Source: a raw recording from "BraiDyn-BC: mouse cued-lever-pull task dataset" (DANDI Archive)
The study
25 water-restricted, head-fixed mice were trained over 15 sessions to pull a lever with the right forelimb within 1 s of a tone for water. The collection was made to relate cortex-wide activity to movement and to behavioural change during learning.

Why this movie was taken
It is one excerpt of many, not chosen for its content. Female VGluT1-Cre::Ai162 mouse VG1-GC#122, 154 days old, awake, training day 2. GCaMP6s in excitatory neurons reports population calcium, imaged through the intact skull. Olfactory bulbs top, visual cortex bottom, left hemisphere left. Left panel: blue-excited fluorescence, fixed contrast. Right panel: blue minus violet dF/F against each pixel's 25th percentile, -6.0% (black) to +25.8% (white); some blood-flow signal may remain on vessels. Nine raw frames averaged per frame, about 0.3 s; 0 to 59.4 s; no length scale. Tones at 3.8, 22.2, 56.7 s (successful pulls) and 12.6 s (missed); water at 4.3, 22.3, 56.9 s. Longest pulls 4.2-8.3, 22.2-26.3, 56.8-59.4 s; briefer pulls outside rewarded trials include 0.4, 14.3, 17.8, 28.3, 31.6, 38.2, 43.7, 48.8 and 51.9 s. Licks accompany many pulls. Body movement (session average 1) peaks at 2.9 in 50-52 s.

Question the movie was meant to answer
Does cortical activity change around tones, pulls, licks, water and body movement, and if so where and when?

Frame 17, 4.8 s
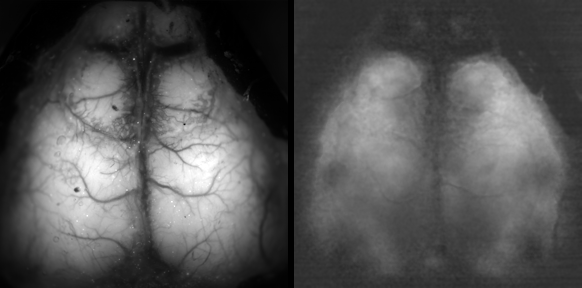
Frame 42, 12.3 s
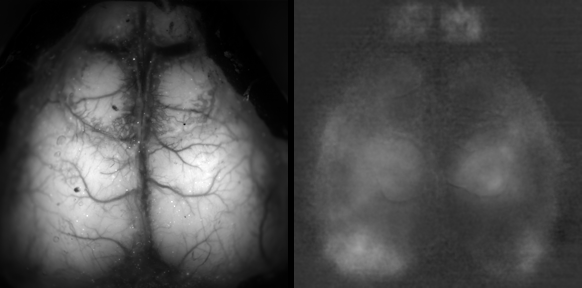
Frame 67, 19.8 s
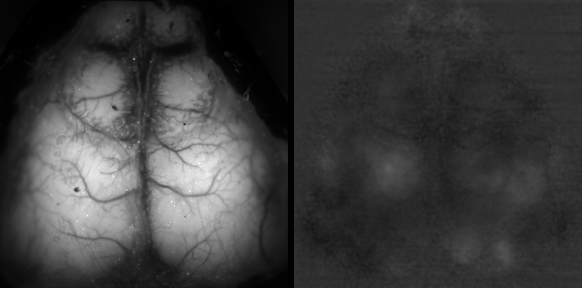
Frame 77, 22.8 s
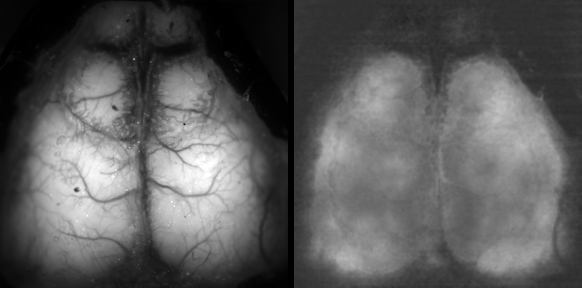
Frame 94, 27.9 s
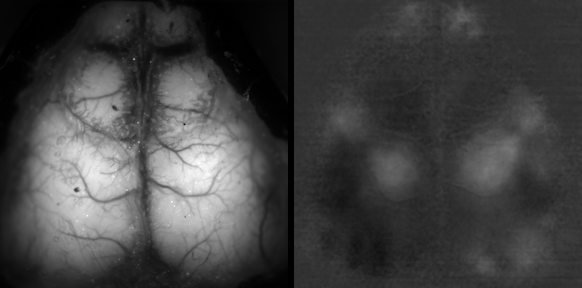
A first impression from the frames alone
The three rewarded tones arrive as somatosensory cortex is in or leaving a dip with frontal cortex slightly raised; the missed tone lands on the falling tail of a burst. Seen: before the 3.8 s tone, limb patches are dark and frontal cortex is raised (3.3 s). Before the 22.2 s tone, oblique somatosensory bands are dark with mildly raised frontal cortex and bright visual foci (21.9 s). Before the 56.7 s tone, somatosensory cortex dips while frontal cortex is spared (55.8 s). At 12.3 s, just before the missed tone, the medial patches are instead still mildly active after the burst near 11.7 s, and everything declines through 13.5 s. Visual foci are present before the missed tone too, so they do not separate the outcomes. Inference: quiet limb cortex with frontal readiness may favour a pull, or a recent burst may leave the mouse unready. With three hits and one miss this is only a hypothesis, and dips also precede unrewarded pulls.

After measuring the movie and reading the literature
Quiet touch cortex before rewarded tones is ordinary
In this clip the touch areas of the mouse's cortex were indeed quiet before all three rewarded tones, but the task only sounds the tone after seconds without pulling, a similar quiet comes before unrewarded pulls, and with only two missed tones in six clips no link to success could be shown.

Between lever pulls this cortex cycles. A pull brings a burst across frontal and somatosensory cortex; limb cortex then falls to about baseline, and frontal cortex creeps up before the next pull. The first reader saw that three rewarded tones fell in the quiet part and the one missed tone on a burst tail.

First, the limit: six clips hold 15 hits and two misses, so whether the state predicts outcome cannot be tested here, nor can movement be matched.

The pixels bear out the description. Before the three hits limb cortex averaged -2.4, -2.2 and -1.8%; before the miss +8.8%. Raw blue fluorescence keeps that order. But the dip is modest, at percentiles 23-39 of no-pull windows, and frontal cortex was as high before the miss (+3.8%) as before any hit.

The task explains most of this. A tone comes only after 3-4 s without a pull. Across six movies, limb cortex is back at baseline about 2 s after a pull and frontal cortex slightly up by 2.4-3.2 s, with no tone. Activity before 15 hits did not differ detectably from activity before 51 unrewarded pulls (p 0.90 limb, 0.57 frontal); the test finds a planted 2% shift but would miss smaller ones.

Some hits may be self-paced pulls: 5 of 15 began within 0.1 s of the tone. Against pure coincidence, the tone-free pull rate predicts 12.0 responses to 17 tones and 15 occurred (p 0.08), so the tone probably adds some. The clips also all open with a hit, which inflates the hit share.

The outcome claim travels poorly. Limb cortex below zero with frontal above it preceded 9 of 15 hits. The second miss followed a hit-like picture: raised frontal cortex, limb cortex near baseline, little movement. One hit followed a steep burst tail. In the reader's favour, frontal cortex was falling before both misses and rising before 10 of 15 hits.

The general idea is in print. A 2026 preprint, abstract only, reports that the phase of a spontaneous brain-wide mode at cue arrival predicts whether a mouse pulls. Jacobs and colleagues linked pre-stimulus somatomotor state to misses, and Mitelut and colleagues described stereotyped activity before self-paced pulls. The source paper gives the tone rule and pull-aligned traces; in the passages read I saw no pre-tone hit-miss comparison.

A proper test would use the 364 sessions, matching time since pull, movement and licks, and dropping pulls faster than about 0.15 s.

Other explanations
1. Quiet limb S1 with frontal readiness makes a tone succeed (reader's idea). For: main clip 3 hits against 1 miss separate clearly in S1; frontal was falling before 2 of 2 misses and rising before 10 of 15 hits. Against: frontal falling before 5 of 15 hits; S1 below zero with frontal above it before only 9 of 15 hits; 1 of 2 misses looks hit-like; no detectable difference from 51 unrewarded pulls. As an effect beyond self-paced timing: 10-15%, not excluded.
2. A recent pull-free burst leaves the mouse unready. For: 1 of 2 misses (12.6 s). Against: hit at 34.7 s in rec_16130760 with S1 falling 17.7 to -2.2; hit at 20.1 s in rec_16130876 with S1 falling 4.6; the other miss followed only a peak of about 1%. As a rule 10%.
3. Movement or licking before the tone sets S1 level. For: movement 0.9 (10-12 s) and lick 11.5 s before the main miss, 0.1-0.2 in quiet bins before hits. Against as a cause of outcome: the rec_16130876 miss was as still (0.1). Not tested formally; movement is known only in 2 s bins.
4. Artefact of blood-flow correction or display. Ordering persists in raw blue: under 5%. The below-zero look is partly made by the 25th-percentile baseline.
5. Excerpting. All 6 clips open with a hit at 3.8-3.9 s, so clips appear cut around successes; this inflates the hit share (15 of 17, against 44/65 and 60/231 in two of the sessions) and could make a chance hit-miss contrast look meaningful.

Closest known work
Nearest: PMC13738511 / PMC13746218 (Chen et al. 2026 preprint; opened both, only the abstract is available): in mouse cortex-wide calcium imaging, the phase of a resting rotational mode when a randomly timed cue arrives predicts whether the animal pulls the lever. Same: pre-cue cortical state against pull. Differs: mode phase, not limb S1 and frontal level. That it uses this dataset is my inference. Left as new: nothing demonstrated here; only the untested regional wording.
PMC7758730 (Jacobs et al. 2020, passages opened): before misses, during enforced quiescence, more 3-6 Hz power, largest in somatomotor cortex; mean fluorescence slightly lower before choices. Differs: visual wheel task, power rather than slow level.
PMC9671502 (Mitelut et al. 2022, passages opened): self-initiated lever pulls with 3 s lockout; stereotyped motor and limb cortex activity seconds before pulls, less body movement, oscillation attributed to repeated pulls. Differs: no tone, no misses.
PMC8186564 (Orsolic et al. 2021, passages opened): motor cortex falls with reduced movement, then rises in anticipation before stimulus onset in trained mice. Differs: visual task, licking.

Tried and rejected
- Frontal level as separator: rejected; the miss equals the highest hit.
- Time since last pull as separator: rejected; 3.6 s before the miss, inside the hit range.
- Pre-hit state different from the state before unrewarded pulls: not found in level or slope (p 0.73 and 0.39); planted shifts of 2% are found, smaller ones are not.
- Correction artefact: same ordering in raw blue.
- Could not be run: hit-miss prediction (two misses), matching for movement (2 s bins), atlas-registered regions (mine were drawn by hand), timing finer than the 0.3 s frame averaging.

